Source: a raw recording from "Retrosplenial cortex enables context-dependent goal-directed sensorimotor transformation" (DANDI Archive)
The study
Thirsty head-fixed mice learn to lick for water within 1 s of a 3 ms deflection of one whisker, but only while one of two background noises plays (alternating every 20 trials). Licking after a tone is always rewarded. The authors ask how context changes the flow of cortical activity from sensation to movement.

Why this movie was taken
It is one excerpt of many sessions, not chosen for its content. Awake mouse RD055, left dorsal cortex imaged through the cleared skull; GCaMP6f in layer 2/3 excitatory neurons (line inferred; the file says GFP). Brighter means more population calcium, but blood volume also alters brightness. One panel, dF/F minus each pixel's 25th percentile, -1.4% (black) to +4.4% (white), without haemodynamic, motion or bleaching correction. Anterior right, lateral up, midline at the bottom; top right corner lies outside the brain. Single cells are not resolved. 200 frames, 0.15 s apart (15 raw frames averaged), 0-29.85 s. Brown noise (whisker not rewarded): 2.9 s and 22.1 s whisker deflections, no lick response; 11.5 s no-stimulus trial, first lick about 12.6 s, no water. Other movements are not listed. Approximate positions (x from left, y from top, %): whisker S1 (36,42), whisker S2 (34,26), tongue/jaw S1 (61,41), tongue/jaw M1 (74,52), whisker M1/M2 (70,81), retrosplenial (43,90).

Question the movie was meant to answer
Does cortical brightness change around unrewarded whisker deflections or an unprompted lick, and if so where and when?

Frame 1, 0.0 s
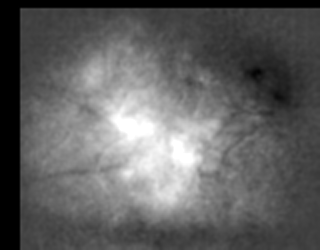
The dorsal cortex of this awake mouse is already active before any listed stimulus, most strongly in its somatosensory areas. GCaMP6f reports summed calcium in layer 2/3 excitatory neurons, mixing spiking with activity in their dendrites and axons. From other work, whisker deflection signals travel through brainstem and thalamus to the matching barrel column in S1, then within tens of milliseconds to S2 and whisker motor cortex; tongue/jaw motor areas help drive licking. The experiment probes whether context gates that flow: under this brown noise, whisker deflection earns nothing, so a sensory response need not become a lick.

Here, signal saturates the display just medial to the marked whisker S1 site and in a second patch farther anterior and medial, probably limb somatosensory cortex. Whisker S1 itself is about 3.4% above its usual low level and S2 about 2%, tongue/jaw M1 and whisker M1/M2 only about 1%, while retrosplenial cortex lies near baseline. Limb or postural movement is the likeliest cause: the dark anterolateral spots also appear around licking in another clip of this mouse, and similar spots appear in mice carrying calcium-insensitive GFP, so they probably mark movement rather than neuronal silence. Whisking or spontaneous activity could contribute. A response at 2.9 s must therefore be judged against a fluctuating background.

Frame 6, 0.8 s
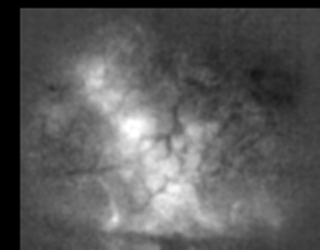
Somatosensory cortex goes through a brief surge that ends well before the first listed whisker deflection, so neither stimulus nor task outcome explains it. The two active patches join by 0.2 s into one zone across probable limb and trunk S1, which saturates the display, stays high at 0.3 s and then subsides. A movement bout with its sensory feedback, or a spontaneous burst, could produce this. The fall over about half a second fits reduced firing plus GCaMP6f's own decay.

The subsidence is uneven: cortex just medial to whisker S1 remains raised, as does a band running posterolaterally, whereas tongue/jaw M1 falls. The midline does the opposite, with retrosplenial cortex climbing from about 0.4% to 2.5% by 0.6 s alongside a bright, vein-like line. Mice carrying calcium-insensitive GFP show the same brightening of midline and veins, so this rise is probably vascular or mechanical, accompanying movement.

As the signal falls, dark branching vessels emerge across the formerly active zone. Arterioles probably dilate there, since in other work blood flow rises within about a second of local activity; their haemoglobin would exaggerate the decline. Brain motion could add to the vessel contrast.

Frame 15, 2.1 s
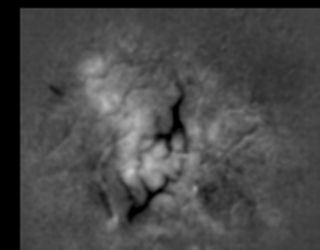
Limb and trunk somatosensory cortex fires a second, more local surge, still before the first whisker deflection at 2.9 s. Signal there rebuilds to display saturation by 1.5 s, stays high through 1.7 s and has dropped markedly by 2.1 s, while the medial patch near the midline fades and the posterolateral band weakens overall. Because these regions do not rise together, a uniform brain-wide arousal change is unlikely. Renewed limb or postural movement, or a spontaneous burst, could drive this surge, but movement is not listed.

The branching vessels darken and widen in fixed positions through both the rebound and the decline, becoming darkest at 2.1 s. This strengthens the case for delayed arteriolar dilation: absorption by the added blood probably deepens the fall in signal, so not all of it is reduced firing. Paired light and dark vessel edges farther anterior suggest slight brain motion as well. Cortex is thus still unsettled as the deflection nears, in both its calcium signal and its blood volume.

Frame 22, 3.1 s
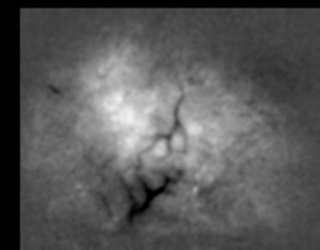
Whisker somatosensory cortex now brightens in time with the whisker deflection at 2.9 s. Calcium signal begins to rise around whisker S1 near the deflection, climbs steeply by 3.0 s and is near display saturation at 3.1 s, about 1.6% above the preceding level; cortex at S2 rises by about 0.9%. Excitation through the thalamus to the barrel column, then onward to S2, is the likely cause; 0.15 s sampling cannot show that order. In a related task this pair of foci appeared in calcium-indicator mice but not in mice with an activity-independent protein (PMC8285666), which supports a neuronal origin.

Tongue/jaw S1 and M1 brighten diffusely at the same time, by as much as S2 or slightly more, whereas whisker M1/M2 rises only about 0.4%. In that related task orofacial cortex instead dimmed briefly after the deflection, so this rise may be another movement, such as whisking, rather than routed whisker input. No lick response followed.

Medial limb/trunk cortex, which had rebounded from 2.4 s, loses signal after 2.9 s, so the rise is not uniform. The lateral vessel thins from about 2.2 s, probably as blood volume recovers, which may add to nearby brightening; the medial vessel stays dark.

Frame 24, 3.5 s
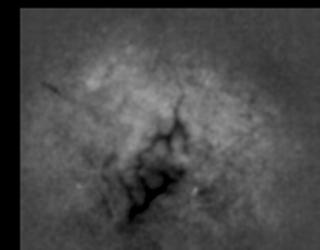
The whisker cortex response is already ending, about 0.6 s after the deflection. Signal around whisker S1 peaks near 3.1 s, dims by 3.3 s while a strip just medial to the site stays bright, and at 3.5 s is only moderately raised. A brief volley, cut short by local inhibition and synaptic adaptation and then smeared by GCaMP6f decay, would give this course. Cortex beside S2 and posterior to it fades less completely, and tongue/jaw S1 falls little, so the anterior signal now nearly matches that of whisker S1. Whisker M1/M2 shows no clear delayed rise, and tongue/jaw M1 does not build up, which fits the absence of a lick response, although one trial cannot show that context gated the flow.

The lateral vessel, which had thinned, darkens and widens again between 3.3 and 3.5 s, and limb/trunk cortex around it dims. Renewed arteriolar dilation, perhaps driven by the evoked activity, probably exaggerates the fall there.

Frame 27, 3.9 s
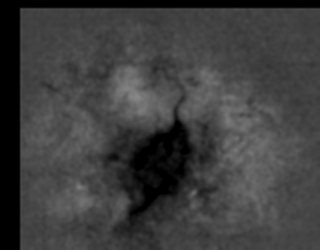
Limb and trunk somatosensory cortex now drops well below its usual signal, too far for calcium simply returning to rest. Tissue between the vessels still held some signal at 3.6 s, but by 3.9 s much of it has reached the display floor along with the vessels. Filling of small vessels and capillaries after arteriolar dilation would darken tissue this way, and a mouse carrying calcium-insensitive GFP shows the same sequence, dark branching vessels and then a dark tissue patch in medial somatosensory cortex. Reduced firing may contribute, but without haemodynamic correction the two cannot be separated.

Whisker cortex keeps fading, about 1 s after the deflection, leaving a modest patch between the S1 and S2 sites. GCaMP6f decay with some continuing activity could explain it, though blood-related darkening at its medial edge may make the patch look more compact. Tongue/jaw S1 and M1 still hold about 1.2-1.4% at 3.6 s, already below their level at 3.1 s, then dim, while whisker M1/M2 barely changes. That gives no sign of building lick-related activity. A weak patch in posterior medial cortex, probably visual, emerges at 3.9 s, its cause unknown.

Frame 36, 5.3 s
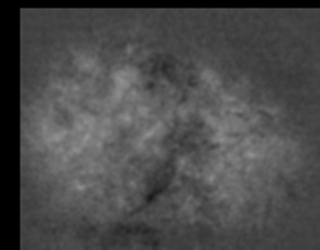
Limb and trunk somatosensory cortex recovers from its deep dip in two quick steps. It stays at the display floor until 4.5 s while the dark zone shrinks toward the medial vessel, lifts by about 1.2% by 4.8 s, pauses, and gains nearly another 1% at 5.3 s, when only the vessel and a slightly darker strip beside it remain. Constriction of arterioles and clearing of extra blood would restore the signal. In mice carrying calcium-insensitive GFP, comparable dark tissue clears by about 2% within 0.7 to 1.6 s, so the speed alone does not require renewed firing, although firing may add to it.

Posterior cortex gives better evidence of renewed activity: the probable visual patch strengthens by 4.3 s, and from 4.8 to 5.3 s signal spreads through lateral and posterior areas that had no deep dip to recover from. Whisker cortex stays near 0.5-0.8% until 4.7 s and reaches about 1.1% by 5.1 s as part of this wider increase, so it is not a late deflection response. A spontaneous or arousal-linked rise is plausible. Retrosplenial cortex does not join it, and motor cortex stays only moderately raised.

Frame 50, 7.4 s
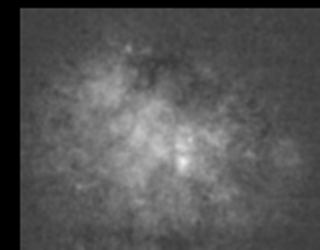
Limb and trunk somatosensory cortex surges again with no listed stimulus, about 4.5 s after the deflection. A small focus in probable limb S1 appears by 6.0 s and persists at a modest level. Between 7.0 and 7.4 s it jumps to near display saturation while surrounding cortex, including tissue medial to whisker S1, brightens too. Such a fast, wide rise fits renewed population firing, perhaps with limb or postural movement and its feedback, although movement is not listed. The medial vessel's dark trace thins to a line by 6.0 s and is barely visible at 7.4 s, so dilation has not yet followed this surge.

Before that, activity shifts among regions: tongue/jaw S1 and M1 dim from 5.6 to 6.0 s as cortex medial to whisker S1 brightens, then posterolateral cortex and a patch near S2 take turns being raised until 7.0 s. Whisker-area activity therefore also arises without deflection, which weakens inference from any single trial. Tongue/jaw and whisker motor cortex do not join the surge strongly.

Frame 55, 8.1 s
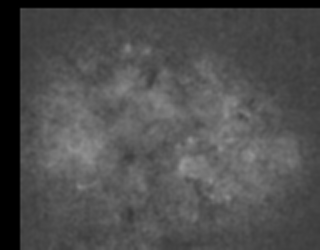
The limb S1 surge ends within about half a second, and activity shifts toward both ends of the dorsal cortex. The limb focus saturates the display at 7.5 s, after the wider zone medial to whisker S1 has already begun to fade, then drops steeply by 7.8 s to a modest remnant at 8.1 s. Brief recurrent or movement-related firing, ended by inhibition and smeared by GCaMP6f decay, would fit.

Posterior cortex, probably visual, strengthens from 7.8 to 8.1 s, and the region around and medial to tongue/jaw M1 rises modestly by 8.0 s. Loss of blood signal is an unlikely sole cause, as neither area had just dipped; a shift in network state or behaviour is plausible. The listed lick is over 4 s away, so the anterior rise is not clearly lick preparation.

Small dark spots medial to whisker S1 and a faint medial vessel trace emerge by 8.1 s. Dilation may be starting, but darkening is much weaker than after the earlier surges.

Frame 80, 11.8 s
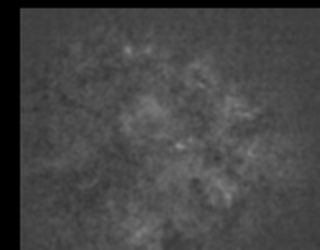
Frontal activity strengthens and an oblique band of cortex joins it, with no listed stimulus. Anterolateral motor cortex reaches about 1.6% by 9.0 s and stays above 1.2% until 9.8 s. Meanwhile a band runs from cortex anterior to whisker S1, through probable limb S1, to the edge of whisker M1/M2; it appears by 9.3 s, when the whisker S1 site is comparatively dim, peaks near 9.5 s, narrows by 9.9 s and has largely faded by 10.7 s. Coactive limb sensory and frontal motor cortex would suit a posture or limb movement, or a spontaneous event; behaviour is not listed.

Whisker S1 then becomes a broad low-signal zone at 11.3 s. By 11.8 s, a weak patch has appeared at its anteromedial side while posterior cortex dims. A rise within half a second hints at some renewed firing, although blood volume may contribute. It follows the no-stimulus trial onset at 11.5 s, so deflection cannot explain it. Faint patches in retrosplenial cortex and beside whisker M1/M2 build slowly from about 8.5-9 s and persist in place, more like gradual blood or position changes than bursts.

About 0.8 s before the first lick, tongue/jaw M1 shows no build-up, arguing against a large, early preparatory rise.

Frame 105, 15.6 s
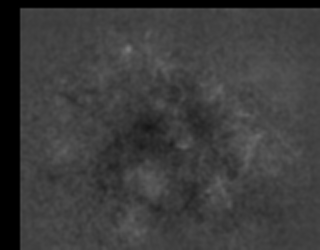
Anterior motor cortex activates weakly around the first lick at about 12.6 s. Signal around tongue/jaw M1 rises from about 0.3% to 0.9% at 12.3 s, just before the lick, then eases; after the lick a diffuse patch anteromedial to the marked site, toward anterolateral motor cortex, reaches about 1.2% at 13.2 s and is mostly gone by 14.4 s. This timing suits late preparation followed by tongue and jaw movement, but arousal or other movement remains possible. Tongue/jaw S1 dips to about -0.2% at 12.6 s and climbs to about 0.6% by 13.2 s. Whisker S1 and S2 and limb cortex rise with it, so lick feedback cannot be singled out.

Whisker S1 lies in a low zone at 12.4 s, while posterior cortex brightens and then expands laterally by 13.1 s. Activity then flares just medial to whisker S1 at 13.5 s, in medial limb/trunk cortex at 14.1 s and again, more weakly, at 14.9 s, and partly near S2 at 15.0 s: a shifting state, not one lick-locked wave.

From 15.5 s, cortex medial to whisker S1 falls sharply, sparing a medial patch. It follows those flares by about a second, so delayed vessel filling and reduced firing could both contribute.

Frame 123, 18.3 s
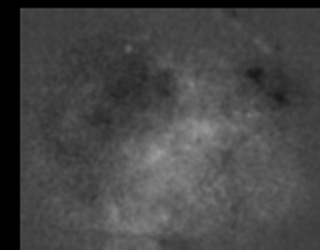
Limb and trunk somatosensory cortex abruptly re-enters a strong active state, with no listed stimulus. Retrosplenial and neighbouring posterior medial cortex brighten first, at 18.0 s. By 18.2-18.3 s signal rises along an oblique band from the cortex just medial to tongue/jaw S1 to the posterior midline, and more weakly across frontal motor cortex, while whisker S1 and S2 stay low. A limb or postural movement with sensory feedback is plausible: the anterolateral dark spots and the edge near the midline reappear at 18.2 s within a single sample, faster than dilation usually develops, as expected from brain motion.

Before this, the dip medial to whisker S1 recovers by 16.5 s. A compact focus then forms beside whisker S1 by 17.0 s, sharpens at 17.4 s and is gone by 17.9 s, within a wider fall. With no deflection listed, spontaneous firing or whisking could drive it, so a local rise here is not specific to stimulation. The patch near whisker M1/M2 keeps much the same contrast before and during that focus, so it gives no evidence of an S1-to-motor relay in either direction.

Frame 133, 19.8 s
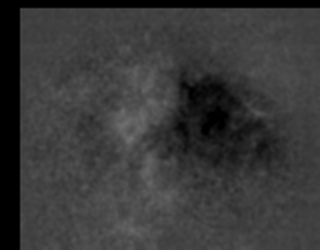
Limb somatosensory cortex completes the surge, then probable forelimb S1 and tongue/jaw S1 collapse into a deep signal loss, with no listed stimulus. The band peaks at 18.8 s, brightest just medial to tongue/jaw S1, and dims by 19.1 s. By 19.4 s its anterior half has faded, while activity persists medial to whisker S1 and a second patch has grown beside S2, both weakening by 19.8 s. The anterolateral dark spots and midline edge also vanish between 19.1 and 19.4 s, supporting brain motion during a movement bout that then ended, though behaviour is not listed.

The dark zone starts by 19.5 s and reaches the display floor at 19.8 s, about 1 s after the peak, spreading toward tongue/jaw M1. The delay suits arteriolar dilation and capillary filling after intense firing, but such a steep fall probably includes reduced firing too. Whisker S1 is spared and stays modestly raised, so the loss is regional.

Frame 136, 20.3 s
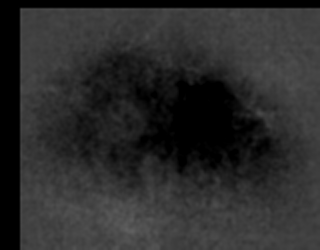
The signal loss now engulfs nearly all lateral somatosensory cortex, so the sparing of whisker S1 at 19.8 s was only temporary. At 20.0 s whisker S1 still holds a modestly raised patch. By 20.1 s it has shrunk to a small remnant while cortex around it and S2 falls, and by 20.3 s whisker S1 is only a slightly less dark island. Whisker S1 loses about 0.9% in one 0.15 s sample. Neurons there may have fallen quiet together, perhaps as movement-related or thalamic drive ended, but speed cannot prove it: regional signal in mice carrying calcium-insensitive GFP can fall as fast.

Probable forelimb S1 and tongue/jaw S1 sit at the display floor over a widening area, and tongue/jaw M1 is also very dark. Blood filling after the earlier surge probably deepens this loss, although distinct branching vessels are not visible.

Whisker M1/M2 changes little, and posterior medial cortex beside the retrosplenial site keeps a weak diffuse signal, so this is not a uniform fall. The deflection at 22.1 s is still 1.8 s away.

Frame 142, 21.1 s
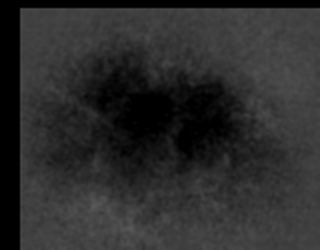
The signal loss now shifts posteriorly. Whisker S1 loses its last remnant as tongue/jaw M1 starts to recover. The island at whisker S1 is gone by 20.4 s, and by 20.6 s one dark zone at the display floor runs from near S2, past the anterior side of whisker S1, to tongue/jaw S1. It then splits, with slightly brighter cortex between two cores from 20.7 s: at 21.1 s one lies just anterior to whisker S1 and the other at tongue/jaw S1, which remains at the floor while tongue/jaw M1 has partly lifted.

This order mirrors the earlier activity, which faded anteriorly first and persisted beside S2 and medial to whisker S1 until about 19.4 s. Delayed vessel filling following local firing would explain that, with quieter neurons adding to the loss; a travelling lull in firing remains possible.

Posterior medial cortex stays weakly raised and whisker M1/M2 nearly steady. The next deflection, 1 s away, may meet a whisker S1 whose baseline is recovering, which could mimic or mask a response.

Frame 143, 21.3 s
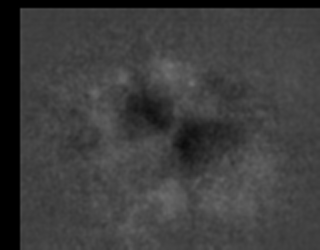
Most of lateral somatosensory cortex leaves the signal loss in a single step, about 0.8 s before the next deflection. Within one 0.15 s sample, whisker S1 gains about 1.3% and tongue/jaw S1 about 1.6%, signal returns around S2 and in medial limb/trunk cortex, and small patches near and anterior to S2 rise slightly above their surroundings. Regional dips in mice carrying calcium-insensitive GFP clear more slowly, by at most about 0.9% per sample, so neurons probably resumed firing together. Movement produces steps this large in those mice too, but with bright veins and midline that are not seen here. This modestly weakens my 21.1 s emphasis on vessel filling. The outer cortex hardly changes, arguing against an illumination shift.

Two cores lag behind, one just anterior to whisker S1 and one in probable forelimb S1 medial to tongue/jaw S1, reaching toward tongue/jaw M1. Continued local silence or residual blood could hold them down. Whisker M1/M2 and neighbouring medial cortex rise modestly, so the restart probably extends beyond sensory areas. With no stimulus listed, a spontaneous or movement-linked change in state is plausible, and whisker S1 is already rising before the deflection.

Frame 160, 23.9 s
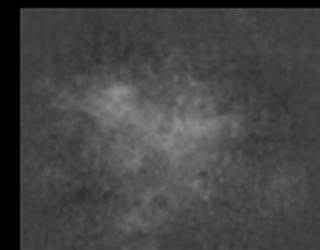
Tongue/jaw cortex bursts shortly before the second deflection, and whisker cortex then responds to the deflection. At 21.5 s tongue/jaw S1 and anterolateral motor cortex jump together to about 2% and fall back within one sample, while the core beside whisker S1 stays dark until 21.8 s. A brief orofacial movement is plausible, although no lick is listed.

At 22.2 s, just after the deflection, calcium is high along a strip through whisker S2 and S1 into cortex posteromedial to S1. S1 rises by about 1.1%, less than in the first trial, and S2 by a similar 0.9%; thalamic input relayed from S1 to S2 is likely. Tongue/jaw S1 and frontal cortex, already low since 21.9 s, do not change, so the anterior brightening at 3.1 s was not a fixed part of the response. The strip largely fades by 22.5 s, without motor build-up or a lick response.

Whisker S1 brightens again from 23.1 s and reaches 2.0% at 23.3 s, above the evoked peak of 1.4%. By 23.9 s activity is strongest between S1 and S2 and spreads into limb and tongue/jaw S1. This is too late for the initial volley; whisking, other movement or spontaneous firing could drive it. A vessel that looks brighter than its surroundings from 21.8 to 23.4 s suggests reduced blood volume, although motion is possible.

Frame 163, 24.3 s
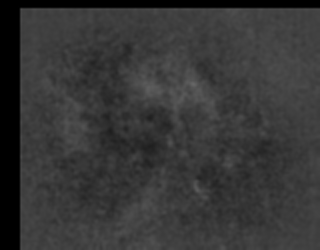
Whisker and limb somatosensory cortex ends its late active episode within about 0.4 s, and the order of decline differs by region. Frontal cortex anteromedial to tongue/jaw M1 and posterior medial cortex dim first, by 24.0 s, while the patch between whisker S1 and S2 still holds moderate signal. That patch is gone by 24.1 s. Activity then centres just lateral to tongue/jaw S1, which strengthens slightly before fading at 24.3 s. A brief burst ended by inhibition or by loss of movement-related drive, plus GCaMP6f decay, would give this course.

By 24.3 s, whisker S1 and the cortex medial and anterior to it sit below their surroundings, though less deeply than at 20.3 s. No dark branching vessels appear, so a fall in firing probably contributes more than dilation. A small patch anterolateral to whisker S1 and a faint posterior one remain, so the lull is not uniform. Tongue/jaw M1 and whisker M1/M2 are low, giving no sign that this late activity led to motor recruitment.

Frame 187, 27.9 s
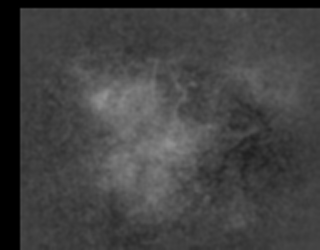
Whisker somatosensory cortex swings between silence and activity, with no listed stimulus. The lull noted at 24.3 s was only the start of a deeper one: whisker S1 and the cortex anteromedial to it fall close to the display floor by 24.6 s, and tongue/jaw cortex follows at 24.8 s. Regions then restart separately. A strip from near S2 to tongue/jaw S1 lights briefly at 24.9-25.1 s while whisker S1 stays down, posterior cortex brightens at 25.4 s, and probable limb S1 jumps by about 1.7% at 25.5 s as tongue/jaw cortex is low again. Whisker S1 is only about half recovered before it falls again at 25.8 s, its core at the floor until 26.1 s. Falls repeating about 1.2 s apart suit synchronized pauses in firing, as in quiet wakefulness in other work. The bordering vessel looks bright rather than dark at 26.1 s, which argues against dilation there.

The second lull refills gradually, leaving a core anterior to whisker S1 at 26.7 s, when a medial focus appears. After a short dip at 27.8 s, moderate activity at 27.9 s spans whisker S1 to medial limb/trunk cortex, with bright spots just posterior to whisker S1 and in limb S1. Movement or spontaneous firing could drive it; tongue/jaw M1 is low and whisker M1/M2 only slightly raised.

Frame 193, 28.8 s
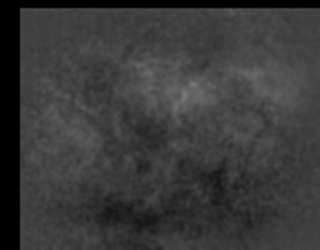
Limb and trunk somatosensory cortex produces one more brief surge with no listed stimulus, and tongue/jaw cortex dips and recovers in its wake. Calcium jumps by 28.1 s across two foci medial to whisker S1, with a weaker extension past its posterior side. By 28.2 s the more anterior limb focus dominates and a smaller focus sits close to whisker S1; both weaken by 28.4 s and are nearly gone by 28.7 s. A short population burst ended by inhibition, then GCaMP6f decay, fits this half-second course; limb movement could drive it.

Tongue/jaw S1 and M1 rise slightly with the surge, darken as it starts to fade, deepest near 28.4 s, then recover by 28.7-28.8 s, when tongue/jaw S1 and cortex anterior to S2 are modestly raised. Because they first move with limb cortex and only later against it, strict competition between the regions is not shown; local inhibition or separate drive remains possible.

At 28.8 s, signal is low anteromedial to whisker S1, beside whisker M1/M2 and near retrosplenial cortex. A small dark spot between the former foci may be a dilating vessel. The surge shows no sign of motor recruitment.

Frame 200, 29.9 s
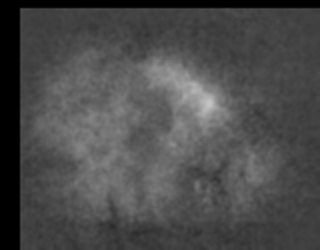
Lateral somatosensory cortex passes through another brief lull, then much of the dorsal cortex restarts together with no listed stimulus. At 28.9 s signal falls around whisker S1 and posteriorly. The deepest loss sits just anterior to whisker S1 at 29.1 s, then around tongue/jaw S1 and M1 and in posterior cortex at 29.4 s. A bright, vessel-shaped line persists while the tissue darkens, as expected if quieter neurons, rather than dilation, lower the signal; this offers an alternative to the reduced blood volume I suggested at 23.9 s.

Recovery starts at 29.6 s in a focus between S2 and tongue/jaw S1. Posterior cortex joins by 29.7 s; by 29.9 s tongue/jaw S1 is brightest and a patch medial to tongue/jaw M1 has risen. Cortex anterior to whisker S1 and retrosplenial cortex lag. Orofacial movement or a spontaneous shift could drive this, but the movie ends before its outcome.

Whisker cortex thus rose after both deflections, yet spontaneous swings are equally large, so two trials cannot isolate context.

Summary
Whisker input reaches S1 through brainstem and thalamus, then spreads to S2 and motor cortex. In this movie, that pathway operates within a cortex that is rarely quiet. Limb and trunk somatosensory cortex surged without listed stimuli near 0.2, 1.5, 7.4, 14.1, 18.8 and 28.1 s, probably through movement feedback or spontaneous firing. The early surges came with bright veins and midline, as in GFP mice, then widening dark vessels and a deep signal loss at 3.9 s, consistent with delayed arteriolar dilation, with reduced firing possibly adding to it.

Whisker cortex brightened within about 0.2 s of both deflections and faded over the next few tenths of a second. Anterior motor cortex rose weakly around the 12.6 s lick. From 19.5 s, lateral somatosensory cortex fell into a deep loss, then recovered mostly in one step at 21.3 s, followed by a single-sample burst in tongue/jaw S1 and anterolateral motor cortex at 21.5 s. Shorter lulls followed at 24.6-24.9, 25.8-26.1 and 29.1-29.4 s. Lateral and posterior cortex had restarted by 29.9 s, when the movie ended.

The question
Partly answered. Whisker S1 rose by about 1.6% and 1.1% after the two deflections (2.9-3.1 s; 22.2 s) and S2 by about 0.9% each time. Whisker M1/M2 showed no clear evoked rise. Tongue/jaw cortex brightened diffusely in the first trial but was unchanged in the second. Around the lick, tongue/jaw M1 reached 0.9% at 12.3 s, just before it, and cortex toward anterolateral motor cortex 1.2% at 13.2 s; tongue/jaw S1 rose from a dip together with other somatosensory areas.

Timing supports whisker responses; the lick link is weaker. Unprompted swings were as large (whisker S1 reached 2.0% at 23.3 s), blood and movement signals are uncorrected, and two unrewarded trials include no rewarded-context comparison, so context gating cannot be judged.

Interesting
1. Signal loss takes two forms. At 3.9 s it merges with dark vessels, a sequence also seen in a GFP mouse, so it is probably mainly blood. At 21.3 s two vessel-free cores remain after a partial recovery faster than GFP dips clear, which hints at reduced firing. Low confidence in the second: a GFP mouse can also show a dark patch without clear vessels. Test with haemodynamic correction (isosbestic excitation or reflectance) and simultaneous electrode recording.

2. Body-map regions restart separately: tongue/jaw and anterolateral motor cortex burst at 21.5 s while a core beside whisker S1 stayed dark, and tongue/jaw cortex, posterior cortex and limb S1 lit in turn at 24.9-25.5 s while whisker S1 lay low. Local inhibition or thalamic drive may set each region's state. Low to moderate confidence. Test by mapping each body part, filming behaviour and recording thalamus.

3. The two deflections met different baselines, raised whisker and limb cortex with dilated vessels versus a cortex just out of a deep loss, and differed mainly in tongue/jaw cortex. Prior state may shape routing even within one context. Low confidence from two trials. Test by sorting many corrected trials by pre-stimulus activity and movement.

